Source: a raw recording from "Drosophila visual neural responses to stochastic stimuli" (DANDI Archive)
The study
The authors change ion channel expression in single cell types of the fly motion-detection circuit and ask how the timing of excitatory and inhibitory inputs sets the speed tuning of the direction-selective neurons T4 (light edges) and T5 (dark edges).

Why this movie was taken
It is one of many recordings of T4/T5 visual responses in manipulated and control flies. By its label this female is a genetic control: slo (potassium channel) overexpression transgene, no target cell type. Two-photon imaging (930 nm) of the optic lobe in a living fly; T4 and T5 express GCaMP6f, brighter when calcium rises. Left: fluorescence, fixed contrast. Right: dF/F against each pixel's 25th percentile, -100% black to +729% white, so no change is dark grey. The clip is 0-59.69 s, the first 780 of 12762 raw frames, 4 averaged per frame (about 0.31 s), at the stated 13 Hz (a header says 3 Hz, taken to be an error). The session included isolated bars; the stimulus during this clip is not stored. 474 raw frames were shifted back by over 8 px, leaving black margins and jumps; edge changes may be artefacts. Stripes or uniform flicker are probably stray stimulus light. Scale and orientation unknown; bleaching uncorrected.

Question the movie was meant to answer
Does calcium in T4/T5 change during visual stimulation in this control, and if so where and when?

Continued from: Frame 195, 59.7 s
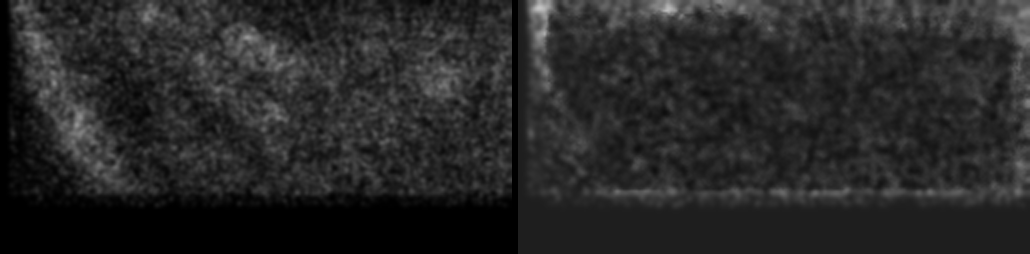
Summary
T4 and T5 compare light- and dark-edge signals from neighbouring points in visual space. Preferred motion depolarises them, calcium enters, and GCaMP6f brightens. Because the columns are retinotopic, a moving stimulus should activate neighbours in turn.

The processes stayed near resting calcium for about 8 s, then a far-end group responded weakly, peaking at 9.8 s. Activity rose near the dense band at 12.0 s and travelled outward across the broad neuropil to the far end at 14.2 s; it was nearly gone by 15.1 s. A second outward sweep ran from 24.0 to 26.2 s. Activity then ran inward at 33–35 s, fading by about 36 s, and inward again at 45.5–47.4 s, ending in a separate lower patch that was gone by 48.6 s. A modest far-end response peaked at 58.8 s. The dense band and thin line joined only in the 12–14 and 33–35 s sweeps. Stray light, visible even outside the tissue, rose before or during those two sweeps and fell around the other two. Light and dark edges crossing the screen in alternation are the likely cause. Between episodes the tissue was quiet.

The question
Yes, calcium changes in this control: in brief episodes at 12–14.5, 24–26.5, 33–36 and 45.5–48 s, and weakly at 9–11 and 57.5–59.7 s, mainly in the broad neuropil and, in two sweeps, the dense band. The ordered rise and decay survive when displaced tissue is compared in register, so frame shifts do not explain them. The link to vision is strong though indirect: episodes accompany changes in stray screen light, and four other control flies of the dataset have episodes at nearly the same clip times, which spontaneous activity or brain movement would not produce. The border dF/F remains an artefact, and depth movement may alter individual patches. The movie cannot show direction tuning without the stimulus record, or an effect of slo by itself.

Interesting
1. Outward and inward sweeps use two adjacent strips, with little overlap except at the far end, and each strip is used both when the screen brightens and when it dims. In other work T4/T5 terminals for opposite directions fill adjacent lobula plate layers (PMC5582866), so the strips are probably two such layers. The separation is well supported; the layer identity is an inference. Bars in known directions, with subtype-specific GCaMP, would test it.

2. The dense band and thin line respond only while the screen brightens, and the band's wave reverses with the sweep. They are probably T4 dendrites in the medulla and a T4 axon, since T4 cells respond to light edges. Strong band responses to brightening recur in four other controls, although two of these also show smaller, later ones around dimming, so the selectivity is only moderately certain. Separate T4 and T5 drivers would settle it.

3. A far-end group responds just as the light begins to rise at 8.6 and 57.2 s, more than 2 s before the first sweep begins; after the second, the clip ends. This could be motion entering at the edge of the visual field, or a response to light onset. The timing is clear, its cause a guess. Comparing edges with full-field brightening would test it.

